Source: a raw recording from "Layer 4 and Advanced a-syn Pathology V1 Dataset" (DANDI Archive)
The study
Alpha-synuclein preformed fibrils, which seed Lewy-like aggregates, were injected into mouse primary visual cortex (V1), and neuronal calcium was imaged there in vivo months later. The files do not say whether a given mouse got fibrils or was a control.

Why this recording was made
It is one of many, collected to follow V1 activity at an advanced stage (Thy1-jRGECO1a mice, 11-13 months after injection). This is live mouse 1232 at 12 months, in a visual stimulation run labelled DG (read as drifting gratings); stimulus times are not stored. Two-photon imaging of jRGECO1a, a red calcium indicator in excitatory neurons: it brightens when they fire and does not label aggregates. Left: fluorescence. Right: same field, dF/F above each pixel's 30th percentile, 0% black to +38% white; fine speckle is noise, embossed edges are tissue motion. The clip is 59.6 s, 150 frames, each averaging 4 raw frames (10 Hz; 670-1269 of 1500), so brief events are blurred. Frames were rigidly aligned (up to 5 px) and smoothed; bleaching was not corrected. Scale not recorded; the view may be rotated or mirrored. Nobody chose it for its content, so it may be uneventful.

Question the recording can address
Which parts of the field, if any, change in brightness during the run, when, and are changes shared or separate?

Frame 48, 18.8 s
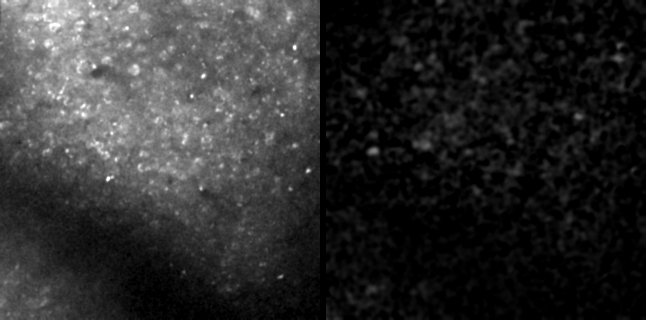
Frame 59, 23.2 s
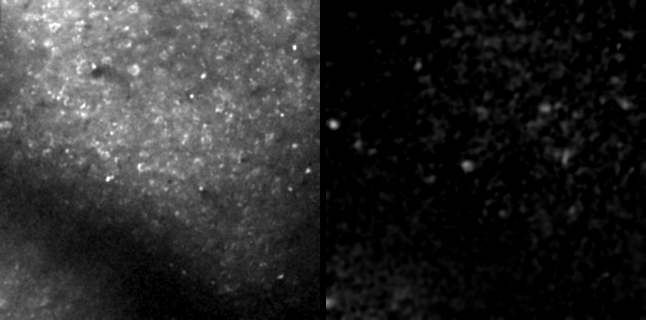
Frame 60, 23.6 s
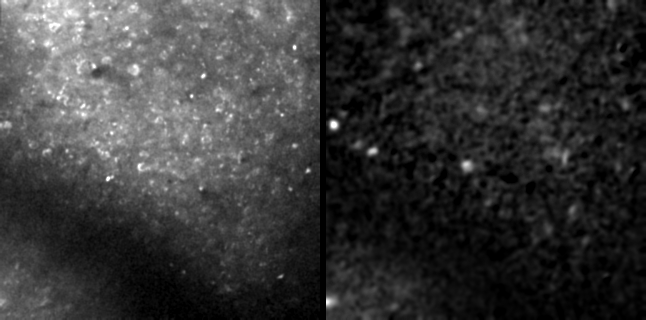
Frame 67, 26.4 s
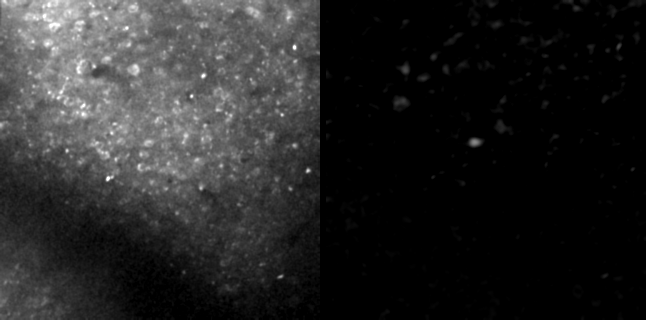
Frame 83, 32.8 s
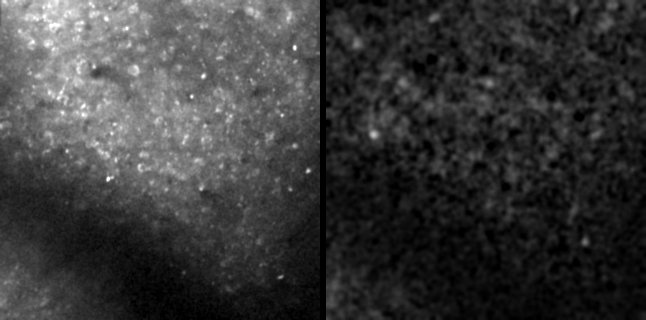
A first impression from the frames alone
A fixed core pair returns with two alternating partner cells. Seen: the same core cell and central site light together at 13.6, 25.2, 45.6 and 57.6 s. At 45.6 s the extra cell is the one beside the dark patch, which is also weakly raised at 13.6 s. At 57.6 s the extra cell is a different one closer to the core, at a position also weakly raised at 25.2 s. The central site has an elongated extension at 13.6 and 45.6 s but looks compact at 57.6 s. So visits 32 s apart share details that visits 12 s apart do not. Inference: the core may respond to orientation and the partners to direction, so each group has a shared part and a step-specific part. The notes report the recurrence but not this partner switch.

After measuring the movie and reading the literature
Core pair returns; partner swap mostly fails checks
In mouse visual cortex during a visual stimulation run, one pair of sites brightens together four times and the overall activity pattern recurs every 32 seconds, but only one of the two proposed swapping partner cells follows the rule, and the wider swap cannot be separated from small tissue movements.

The key tests come first. Folding the full 1500-frame run and aligning it to the stimulus log could not be done. The movement control could be done, and it came out against the population form of the partner switch. Residual displacement is at most 0.38 px, but its vertical part recurs at 32 s. With displacement regressed out, the across-cycle contrast of 137 sites falls from r = 0.24 to 0.03 (p = 0.70); with brightness added it is 0.17 (p = 0.21). Regression may also remove true stimulus responses, so this leaves the switch unproved rather than disproved.

What is seen: the core and central sites rise together at 4 of 4 visits (13.6, 25.6, 45.6 and 57.6 s), by 36-56% and 18-41%, above every other step. They are not silent elsewhere; the core also rises 16-25% at four other steps. Of the two named partners, one of two alternates. The cell beside the dark patch rises 26 and 37% at the visits 32 s apart, and 4 and 3% at the others, and keeps this pattern after regression. The cell near the core rises 13, 15, 11 and 34%: equal in the first cycle, merely large at the last visit. The elongated extension follows the first partner (14, 6, 14, -2%). The first partner also fires at 1.6 s without a comparable repeat at 33.6 s. Across the field only 5 of 137 sites are full alternators at a 1 SD threshold, and 19 of 32 sites with strong cycle-1 contrast keep its sign (p = 0.19), although 25 of 36 do so when chosen in cycle 2 (p = 0.014).

What survives more firmly is ordinary: the general activity pattern recurs at 32 s with a 4-s ripple, also after displacement removal. The 32 s recurrence is seen in 2 of 4 other stimulation movies, unclear in two, and absent in the one spontaneous movie. I infer a repeated sequence of about eight stimuli. Whether the steps differ in direction, orientation or something else is untested; so is any mechanism. The proposed direction account has no specific support.

Four-frame averaging and smoothing cannot create the 32 s period, but alignment leaves sub-pixel movement, and the excerpt contains fewer than two cycles, so each visit type has only two examples.

The nearest paper I opened, PMC5955581, already describes orientation-tuned, direction-tuned and untuned V1 neurons with large trial-to-trial variability, which covers both the shared core and the inconsistent partner. Tuned responses in Thy1-jRGECO1a mice are in PMC6181368. The record has no such analysis and no source paper was found. Nothing bears on alpha-synuclein, since this animal's injection is unknown. Nothing is left as new beyond this field.

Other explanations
1) Residual movement makes the population switch: raised, not dismissed. Residual displacement is at most 0.38 px, but its vertical part recurs at 32 s (r = 0.66 over 7 step pairs) and differs in sign between visit types; removing it takes r from 0.24 to 0.03. Against: stimulus-locked movement or activity-biased shift estimates are collinear with true responses, so regression can remove real signal; A survives. About 0.4 for the population contrast, about 0.05 for A and the core. 2) Chance partner participation around a reproducible core: fits B, A's missing repeat at 33.6 s and 19 of 32 sign agreement; about 0.35 for the named switch as a whole. 3) Orientation-tuned core with direction-tuned partners: untested; in a simple ordered eight-direction sequence opposites fall 16 s apart, where similarity is 0.02, though a scrambled fixed order could permit 12 s. About 0.2. 4) Spontaneous or pathology-driven ensembles: no 4-s or 32-s structure in the one spontaneous movie, from a different mouse; injection status unknown. About 0.03. These are not mutually exclusive.

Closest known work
Nearest: PMC5955581 (opened, passages): awake mouse V1, drifting gratings in 12 directions; of 3023 responsive neurons 2073 were orientation tuned and 540 direction tuned, others untuned, and single trials varied strongly, with weak or absent preferred responses. It covers both shared and step-specific cells and B's failure; differs in normal mice, pseudo-random known stimuli. PMC6181368 (opened, passages): tuned responses to eight grating directions in anaesthetised Thy1-jRGECO1a mice; same indicator line type and area. PMC8397766 (opened, passages): repeated ordered gratings, stable responses in V1, GCaMP6s. PMC8643497 (opened, passages): PFF-seeded mice, S1 hyperactivity and synchrony, no grating sequence. PMC3607066 (opened, passages): separable orientation and direction selectivity. Left as new: nothing beyond this particular field and animal.

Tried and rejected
My earlier claim that the population switch was supported and movement negligible: withdrawn after checks. Exclusive partners: rejected; A and B fire outside core visits. The 3-step contrast is not special: all 21 step-pair contrasts average r = 0.25, 20 positive, before movement control. Cells could not be matched to the same mouse's other runs: cross-correlation peaks about 0.06, a mirrored control 0.075. The coarse step-matrix test was weak in rec_16238675 (mean 0.03, p = 0.049) and not significant in rec_16238618 (-0.02, p = 0.14), although their frame-lag curves favour 32 s. In the main movie, step shuffling gave 0 of 5000 for the 32 s recurrence. Averaging and excerpting: the four-frame average and 1-2-1 smoothing blur timing by about 1 s and cannot create a 32 s period; 0.8 px smoothing and rigid alignment leave sub-pixel movement that can alter weak sites. I used the fluorescence panel, so the display baseline did not enter; 8-bit display clips 1-2% of core and A pixels, which would understate rises. The excerpt is the main limit: 59.6 s holds fewer than two full cycles. Not run, data unavailable: folding all 1500 raw frames and alignment to a stimulus log. Two script errors were rerun.

